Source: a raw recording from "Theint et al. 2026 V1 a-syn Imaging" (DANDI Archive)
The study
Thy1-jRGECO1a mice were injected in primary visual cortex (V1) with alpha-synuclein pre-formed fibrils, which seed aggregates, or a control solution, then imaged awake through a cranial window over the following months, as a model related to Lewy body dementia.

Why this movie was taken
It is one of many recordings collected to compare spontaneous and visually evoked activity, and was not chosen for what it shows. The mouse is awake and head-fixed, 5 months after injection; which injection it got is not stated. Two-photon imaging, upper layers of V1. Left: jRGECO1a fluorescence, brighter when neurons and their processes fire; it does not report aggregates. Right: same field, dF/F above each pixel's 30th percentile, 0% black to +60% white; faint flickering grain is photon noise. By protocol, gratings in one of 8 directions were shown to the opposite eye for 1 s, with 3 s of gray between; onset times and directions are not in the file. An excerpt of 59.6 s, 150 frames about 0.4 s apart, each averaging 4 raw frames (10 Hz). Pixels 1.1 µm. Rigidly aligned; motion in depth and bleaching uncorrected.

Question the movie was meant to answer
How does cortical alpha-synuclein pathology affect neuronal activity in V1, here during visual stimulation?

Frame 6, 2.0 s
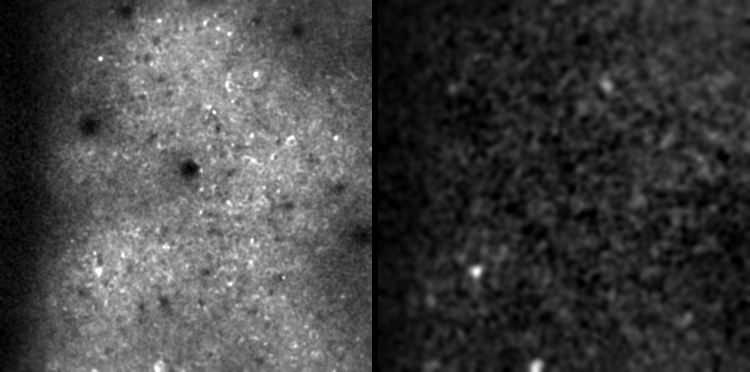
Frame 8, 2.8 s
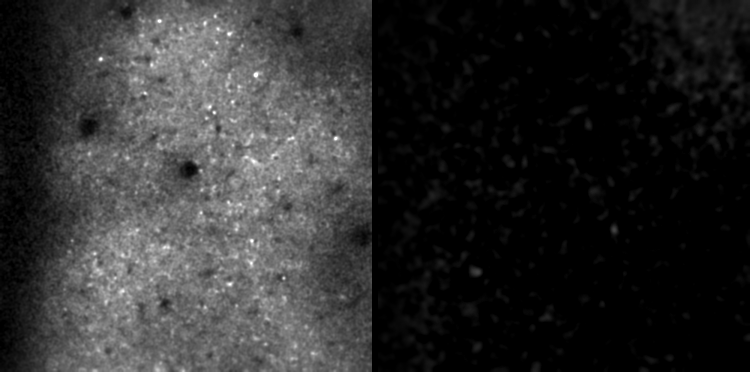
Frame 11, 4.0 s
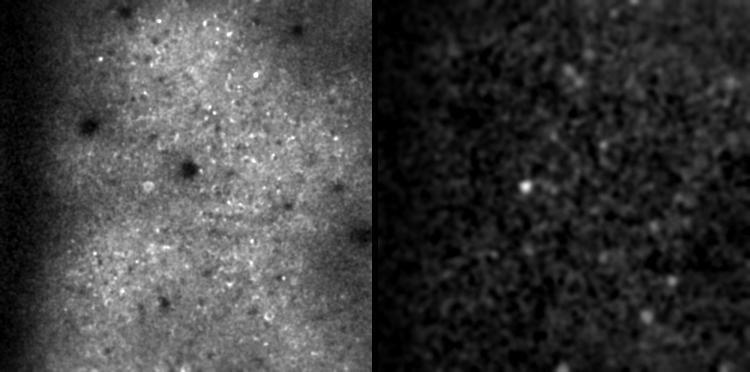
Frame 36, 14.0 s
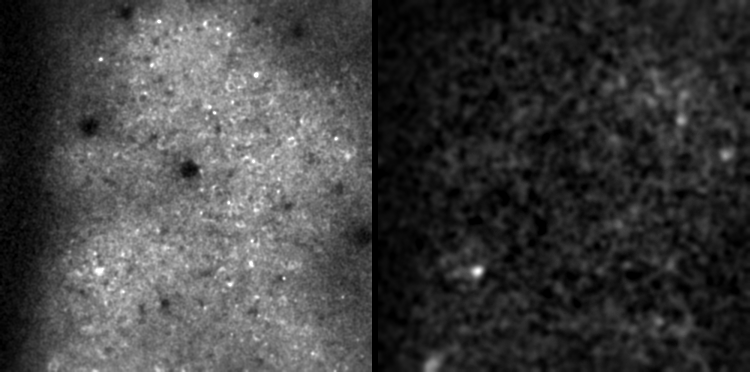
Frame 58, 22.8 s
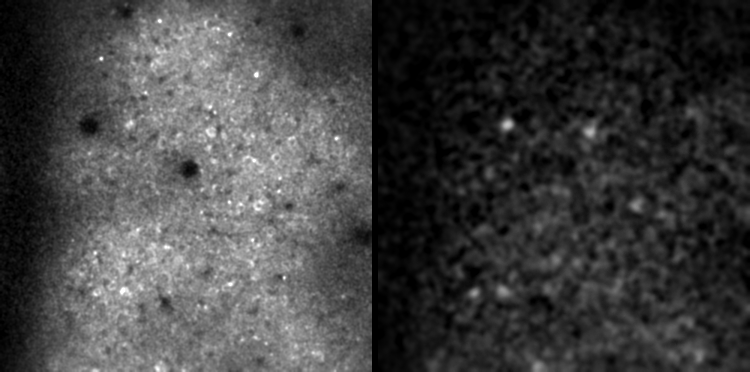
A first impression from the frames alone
A possible hidden 32 s repeat, the length of one full set of eight gratings. Seen: in the sampled frames the lower-field neuron rises weakly to moderately at about 1.6-2.0, 10.0, 22.0, 34.0, 42.4 and 54.0-54.4 s. The last three times lie about 32 s after the first three. The upper-cluster neuron is raised at 1.6-2.0 and 34.0 s, and at 22.0 and 54.0 s, though it rises on many other cycles too. Deep field-wide troughs also pair loosely: 2.8-3.2 with 35.2-35.6, 8.0 with 39.6, and 19.2 with 50.8-51.2 s. Inference: eight directions at 4 s each make 32 s, so a fixed presentation order would give direction-selective neurons this repeat, and stimulus identity could be partly recovered without the onset file. Less than two blocks are visible. The lower-edge burster matches at 2 and 34 s but not at 22 and 54 s, and the vessel neuron matches only in part, so chance is a serious alternative.

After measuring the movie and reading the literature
Neurons hint at a 32 s repeat, unproven
In one one-minute recording, the pattern of which visual neurons answer each grating is slightly more alike eight gratings (32 s) apart than chance predicts, as a fixed order of eight directions would give, but neither of two other grating recordings confirms it after correction, so chance remains a serious alternative.

The two decisive tests, the stimulus log and the full 150 s recording, were not available. The replication that could be run did not hold: after correcting for 30 choices of response window, neither of two other grating movies shows the repeat (p=0.054 and 0.20).

The mouse sees a one-second grating every four seconds, and the field follows at 4.0 s. The question is whether particular neurons also repeat every eight gratings, as tuned cells would if eight directions came in a fixed order.

The reader's lower-field neuron does rise at all six stated times and its responses correlate at r=0.86 at 32 s, but it was chosen for that. It also fires strongly at 14.4 s, with only a weak partner at 46.4 s. The other three named cells are not individually significant (p 0.11, 0.15, 0.86), and field-wide trough depth does not repeat (r=-0.10).

The fairer test takes 67 cells chosen only for locking to the four-second cycle, removes the shared signal and shuffles cycle order. Similarity at eight cycles exceeds chance (p=0.002; p=0.015 after window correction at the lag named beforehand). Five of seven later cycles most resemble the one exactly eight earlier (p=0.0007). The excess sits in the response part of the cycle and peaks at 32.0 s.

Several measurements temper this. Only 4 of 67 cells are singly significant, with 3.4 expected, and dropping eight cells removes the effect. Counting all ten lags and 30 windows, p is 0.13. The same scan throws up hits at unpredicted lags: 20 s here, 12 and 24 s in the other grating movies. Black-screen movies show none after correction (0 of 3). A raised similarity at three steps modulo eight (p=0.011, best of four) would suit opposite directions in a fixed order, but was noticed afterwards.

Projection, averaging and alignment are unlikely sources, since they cannot create a cell-specific eight-cycle pattern; motion in depth is reduced, not excluded. Excerpting does matter: under two blocks remain, so seven pairs carry the result.

What is seen is a small 32 s likeness in 1 of 3 grating movies. Its cause is untested. A fixed order is about even odds, with chance under a randomised order close behind; opened grating studies do randomise. The nearest opened work, PMC11015011, already relates activity-defined ensembles to orientation. Any novelty is limited to this dataset's labels. Nothing bears on alpha-synuclein. The source paper could not be read and its Methods may settle the order.

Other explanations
1. Chance likeness under a randomised order: about 43%. For: two opened grating papers randomise direction order (PMC6448874, PMC11015011); only 7 cycle pairs; hits of the same size at other lags and in other movies; replication absent. Against: lag named beforehand, 5 of 7 matches, sharp 32.0 s peak.
2. Slow arousal or locomotion rhythm near 32 s: about 5%. Not recorded, so not tested directly. Against: common signal removed, no excess in the other windows of the cycle, none in 2 black-screen movies of the same mouse after correction.
3. Artefact of recording or processing: about 2%. Averaging 4 raw frames makes 32 s exactly 80 frames but cannot create an eight-cycle pattern that differs between cells; rigid alignment and single-plane projection leave motion in depth, which local background and pre-stimulus subtraction reduce but do not remove; no duplicate frames. Excerpting matters more: under two blocks are kept, giving 7 pairs and making chance agreement easier.
4. A few dominating neurons: partly true. Dropping 8 of 67 removes it (z 1.07), yet trimming the top 5 in data and null alike leaves p=0.003.
5. Field-trough repeat: not supported, r=-0.10.

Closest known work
Nearest: PMC11015011 (passages opened). V1 ensembles found without stimulus information line up with grating orientation. Same: stimulus structure seen in activity alone. Differs: eight directions in random order, checked against known times, no repeat period sought. What would be left as new is only an inference about this dataset's stimulus order.
PMC4040453 (passages opened): eight directions decoded from V1 calcium activity by template matching. Differs: trained with the stimulus log.
PMC6448874 (passages opened): grating directions in random order in each repetition; shows that a fixed order cannot be assumed.
PMC8643497 (searched within; no grating passage returned): cortical alpha-synuclein fibril model; the passage seen concerns whisking and stationary epochs.

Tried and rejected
- All 395 detected cells without pre-stimulus subtraction: lag 1 dominated (slow drift); lag 8 was z 2.83, p=0.0015 at the response phase and z -1.7 to 1.4 at the nine other phases.
- Cells locked at the cycle's second phase (3.2, 3.6 s): no repeat, z -0.13 and -0.62.
- Excess dispersion of cycle-pair similarity over independent shuffles, a log-free sign of stimulus identity: only z 1.9 here.
- Field trough depth: no repeat. Peak height r=0.63 from 7 pairs, significance not tested.
- Common order across mice: best of eight shifts r=0.62 for main against 6181, best 0.38 for main against 5941, 0.18 between those two; not accepted.
- Simulated power: 67 cells detect a 20% stimulus-driven share nearly always, 5% only a third of the time, so the negative movies do not exclude a fixed order with weak tuning.

